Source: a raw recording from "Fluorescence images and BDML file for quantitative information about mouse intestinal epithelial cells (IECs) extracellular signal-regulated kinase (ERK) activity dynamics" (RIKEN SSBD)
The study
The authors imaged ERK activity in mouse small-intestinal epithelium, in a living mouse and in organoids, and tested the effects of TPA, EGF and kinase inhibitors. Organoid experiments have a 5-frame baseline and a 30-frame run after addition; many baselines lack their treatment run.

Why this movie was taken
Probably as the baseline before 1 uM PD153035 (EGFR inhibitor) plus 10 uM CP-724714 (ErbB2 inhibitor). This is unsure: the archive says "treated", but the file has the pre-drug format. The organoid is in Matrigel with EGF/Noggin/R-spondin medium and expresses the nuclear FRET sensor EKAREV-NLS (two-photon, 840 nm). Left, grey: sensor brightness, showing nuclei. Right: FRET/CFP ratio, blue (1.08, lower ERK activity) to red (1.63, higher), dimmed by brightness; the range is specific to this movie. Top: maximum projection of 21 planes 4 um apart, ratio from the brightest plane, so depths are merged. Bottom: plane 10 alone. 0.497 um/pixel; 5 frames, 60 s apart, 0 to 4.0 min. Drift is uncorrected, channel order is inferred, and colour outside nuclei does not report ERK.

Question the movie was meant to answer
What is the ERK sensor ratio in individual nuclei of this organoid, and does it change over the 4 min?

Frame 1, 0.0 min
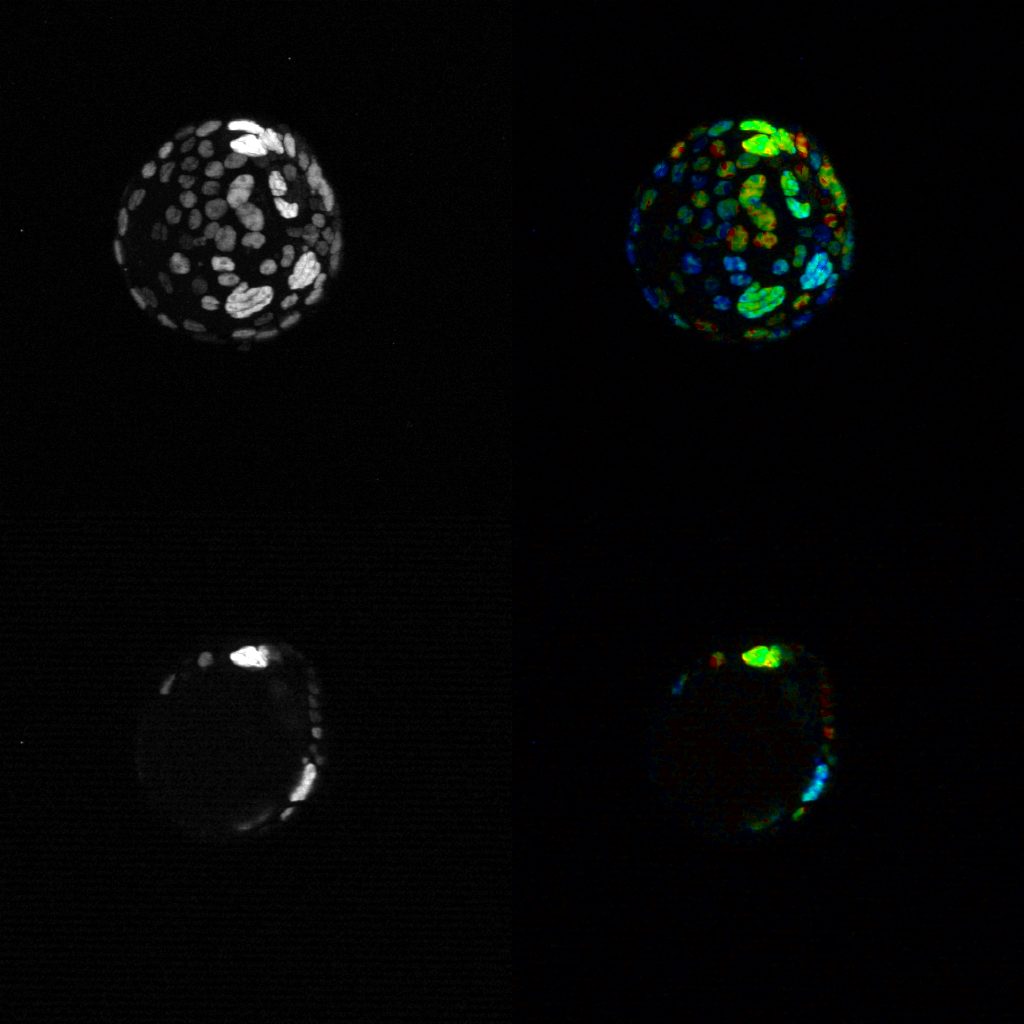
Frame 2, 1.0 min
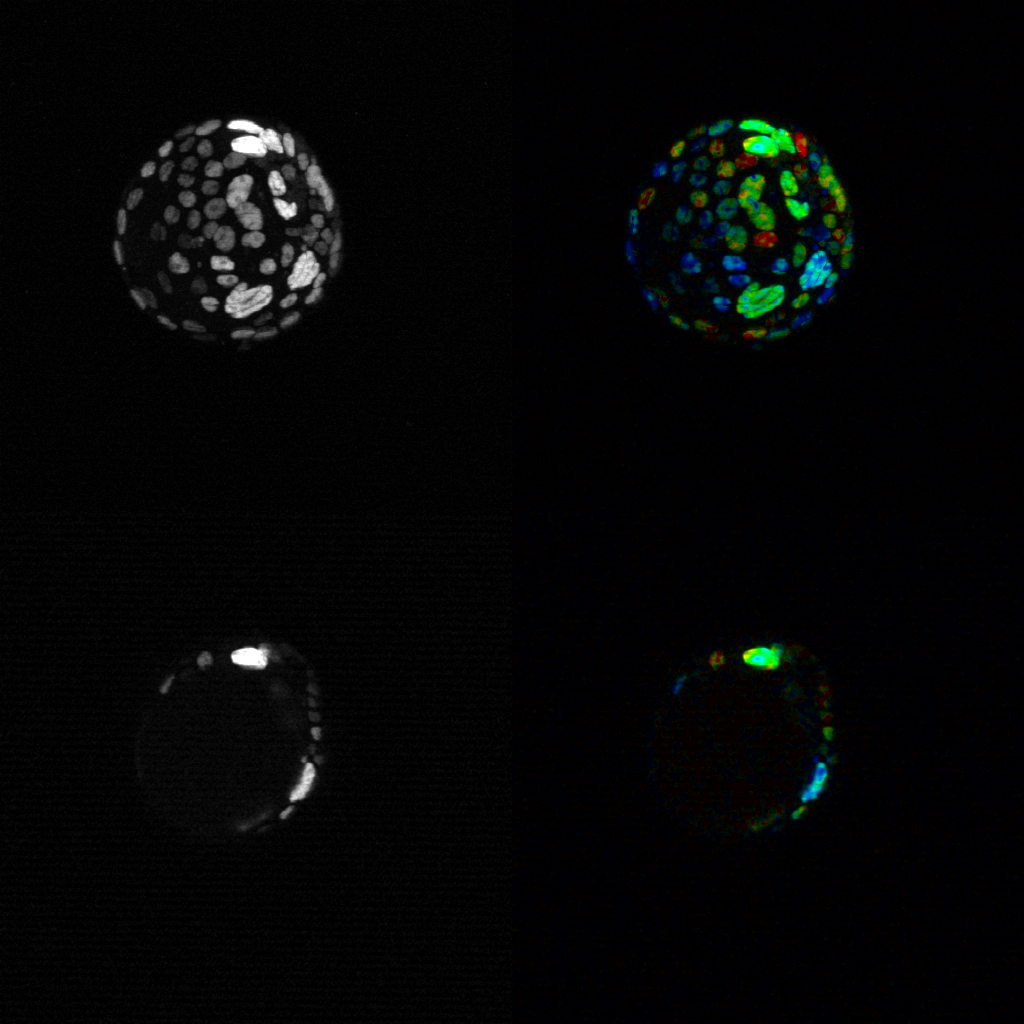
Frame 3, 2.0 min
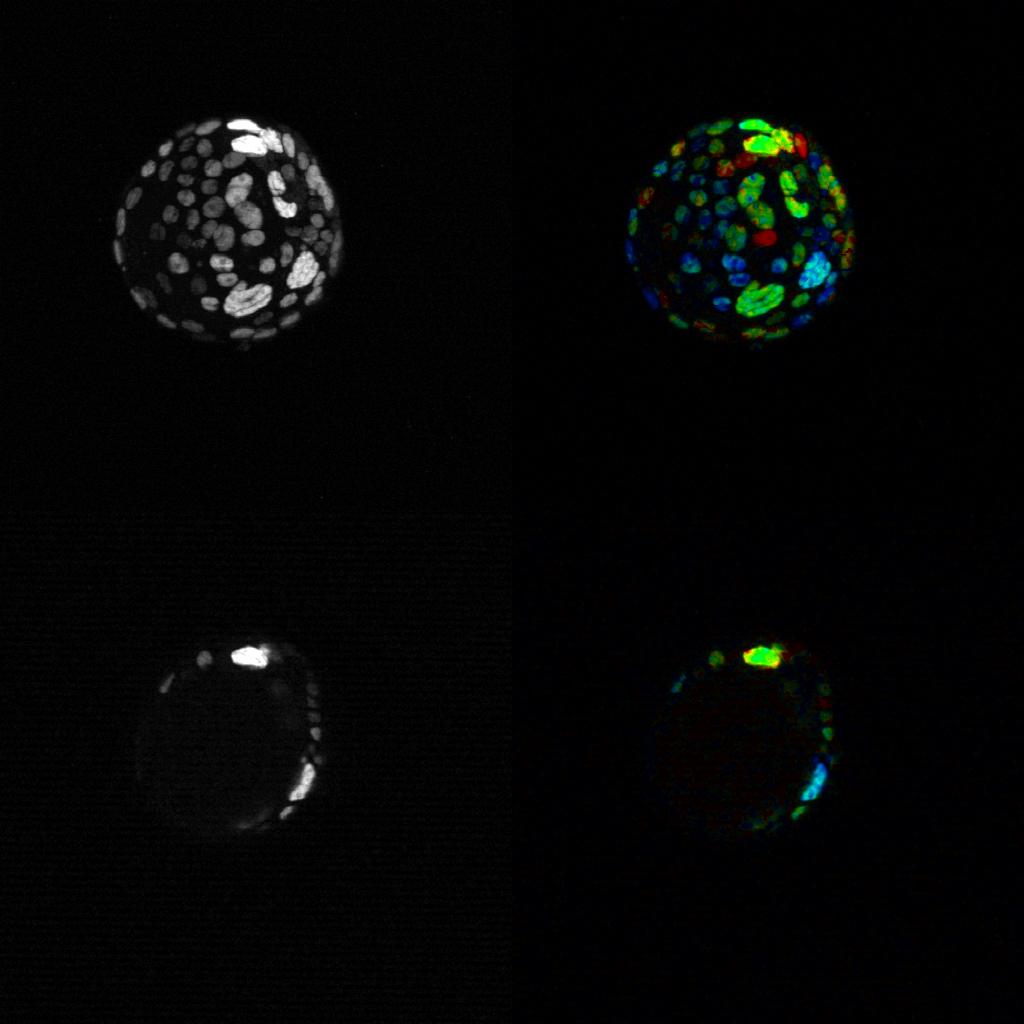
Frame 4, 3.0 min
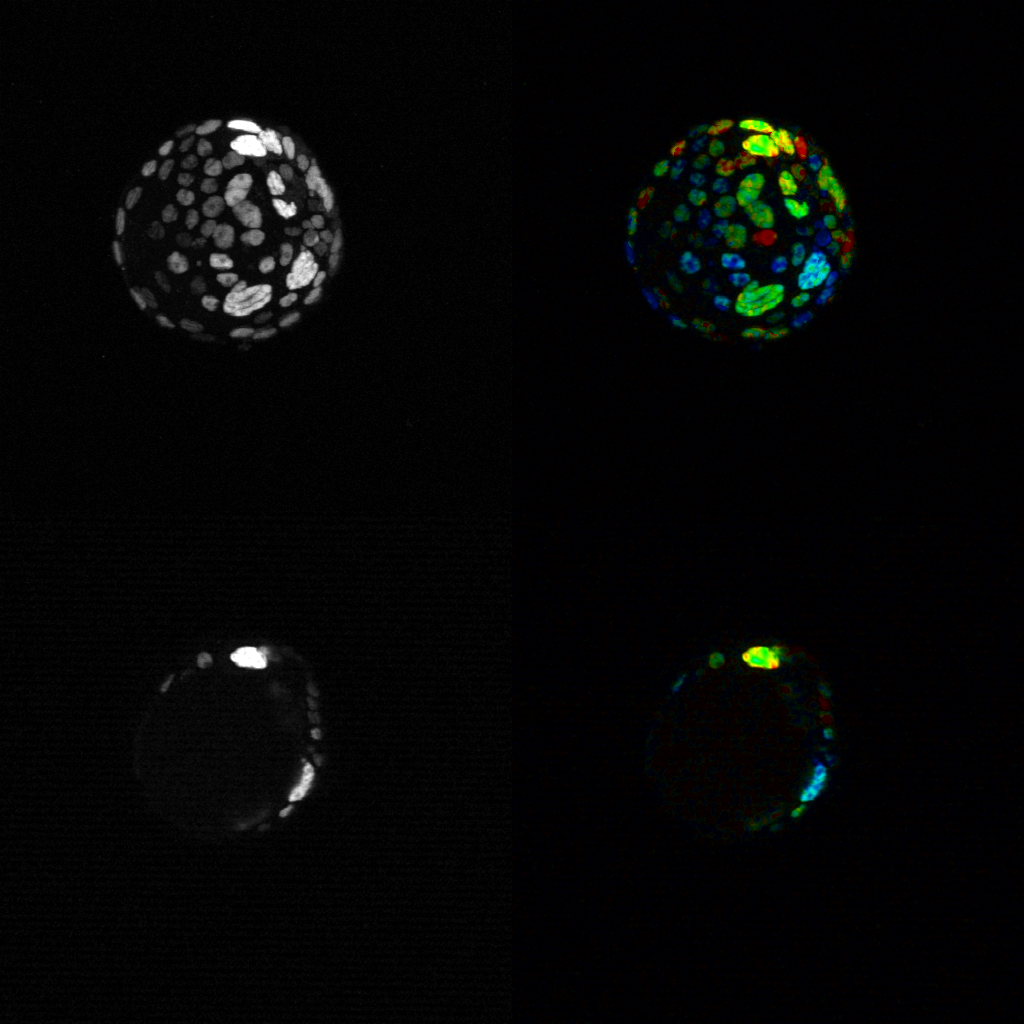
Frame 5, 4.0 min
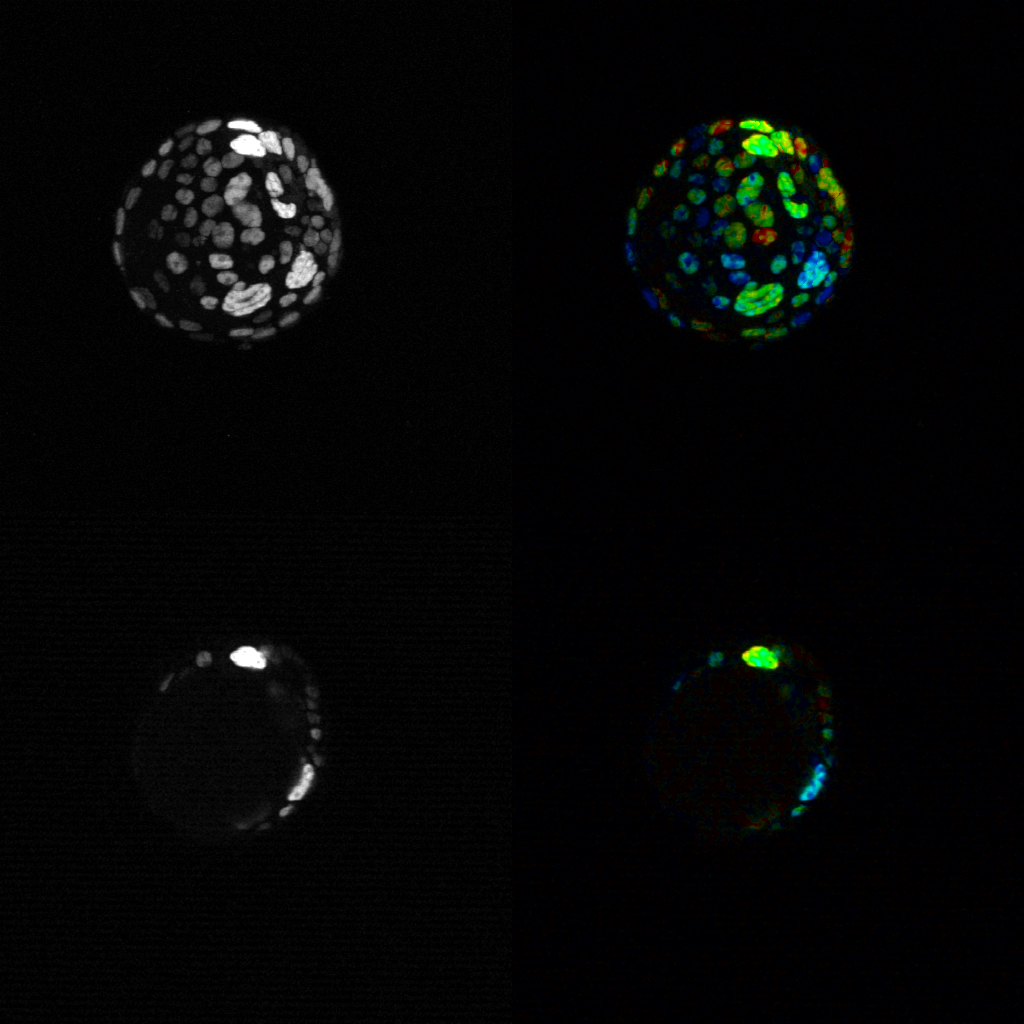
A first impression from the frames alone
Two touching cells nearly exchange ERK levels over 4 minutes. The flat nucleus climbs steadily (1.23 to about 1.55) while the small neighbour falls steadily (1.52 to 1.24), the fall also appearing in the single plane. A shared stimulus, detector drift or a drug acting equally on both cells would not produce mirrored trends. The exchange could be coincidence between independent pulses, or a ligand-releasing or refractory cell affecting its neighbour. Only the opposite trends are seen; any coupling is inference.

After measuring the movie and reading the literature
Opposite ERK changes in neighbours fit independent pulses
In one intestinal organoid, one cell's ERK signal rose while a nearby cell's fell over four minutes, but in four organoids such opposite changes were about as common between neighbours as shuffling predicts, so chance overlap of separate pulses is the simplest reading.

Tests that could not be run come first: no hour-long recording, dead sensor, full-depth stack or ligand-shedding block exists for this field, so cause is untested. The finding rests on one pair of cells in one movie.

Intestinal epithelial cells in organoids raise and lower ERK activity in short pulses. The changes the first reader saw are real. The flat nucleus goes from 1.25 to 1.56 and the small one from 1.54 to 1.24. Drift-corrected outlines give the same values. Both halves of each nucleus agree, and plane 10 repeats the fall of the small nucleus. Noise and lateral drift do not explain this. The weaker half is the flat nucleus: it sits at the rim, is seen only in the projection, and at the right rim the projection misstates some levels. Still, 7 of 7 regions with a clear change in plane 10 change in the same direction in the projection.

Two parts of the description fail. The nuclei are 2-3 um apart in projection and probably about 19 um apart in space (inferred), so contact is not shown. The flat nucleus dips before it rises.

Does one cell drive the other? No count supports it. Opposite neighbour pairs number 1 against 1.2 expected by shuffling, or 4 against 2.2 with fixed outlines (P=0.19). Over 164 nuclei in 4 pulsing organoids they number 9 against 7.4 (P=0.31), and a high neighbour does not predict a later rise (P=0.33). Chance alone puts a strong riser near a strong faller in 12-27% of shuffles.

Some results speak against full independence. The exchange is the largest in the movie (P=0.07-0.09), though it was picked for that, and the CHIR organoid before drug has another (P=0.09). In one baseline and in windows of the starved and CHIR movies, neighbours tend to change together (P from 0.04 to below 0.001, uncorrected); shared focus change could do this. The tests are weak: four planted pairs are found only 23% of the time. Rare coupling is therefore not excluded, and I claim only that mirrored neighbours show no detectable excess here.

The nearest paper opened, and the likely source, is PMC5988836. It reports spontaneous, aperiodic pulses in most organoid cells and no propagation in this EGF-rich medium. One cell entering a pulse as a nearby one leaves its own is expected from that account. What remains as new is a single anecdotal pair. Coincidence of separate pulses is about 88% likely.

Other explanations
1. Coupling between the two cells, by a ligand relay from the small to the flat cell or by inhibition: about 6% together. For: order of events fits a relay. Against: no neighbour excess and no lag effect; propagation reported absent in ENR medium. Needs long recordings and ligand-shedding block, not available.
2. Projection mixing depths in the flat nucleus: about 5%. For: it lies at the rim and has no single-plane check; at the right rim, projection and plane 10 disagree in level for at least 3 nuclei (e.g. 1.26 v 1.63; 1.11 v 1.36). Against: its brightness and outline are stable; net changes correlate between projection and plane (r=0.81, 15 regions) and agree in sign in 7 of 7 with change above 0.1. Does not apply to the small nucleus.
3. Detector or lateral drift, photon noise: about 1%. Opposite signs in the same frames, frame means 1.28-1.30, within-nucleus SEM 0.01-0.02.
4. Drug effect: very unlikely; the file is probably pre-drug, and in the paper EGFR plus ErbB2 inhibition abolishes pulses.

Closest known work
Nearest opened: PMC5988836, same sensor, organoid and medium; spontaneous single-cell pulses, no propagation in ENR. What is left as new is only this single opposite pair and the shuffled-neighbour count, which found no excess.
PMC4337632 (opened, passages only): ERK bursts spreading to neighbours in mouse skin; positive coupling, not mirrored.
PMC9499537, PMC7395546, PMC7498266 (abstract openings only, not opened): ERK waves from apoptotic cells in human colonic monolayers; pulsatile and basal ERK in epidermal stem cells; non-cell-autonomous ERK effects of oncogenes.
Searches on anti-correlated neighbours and lateral inhibition of ERK returned no paper on mirrored exchange; two searches do not show absence.

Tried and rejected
A first crop missed the organoid. Per-frame tracking lost many nuclei in the other movies (14-24 left in some CHIR windows) and merged two of the brightest nuclei in the main one; repeated with fixed drift-corrected outlines, same conclusion. The a check shuffle used median-centred changes, so its null was not zero (same-direction pairs there 7 v 4.2, P=0.11, and 10 v 6.3, P=0.07); replaced by mean-centred tests. Positive controls: large changes before and not after EGFR inhibitor in the CHIR movie (net-change SD 0.098 to 0.027); planted mirrored pairs recovered only when numerous. Tests that cannot be run here: full-depth ratio, hour-long tracking of this field, dead sensor, shedding inhibitor.

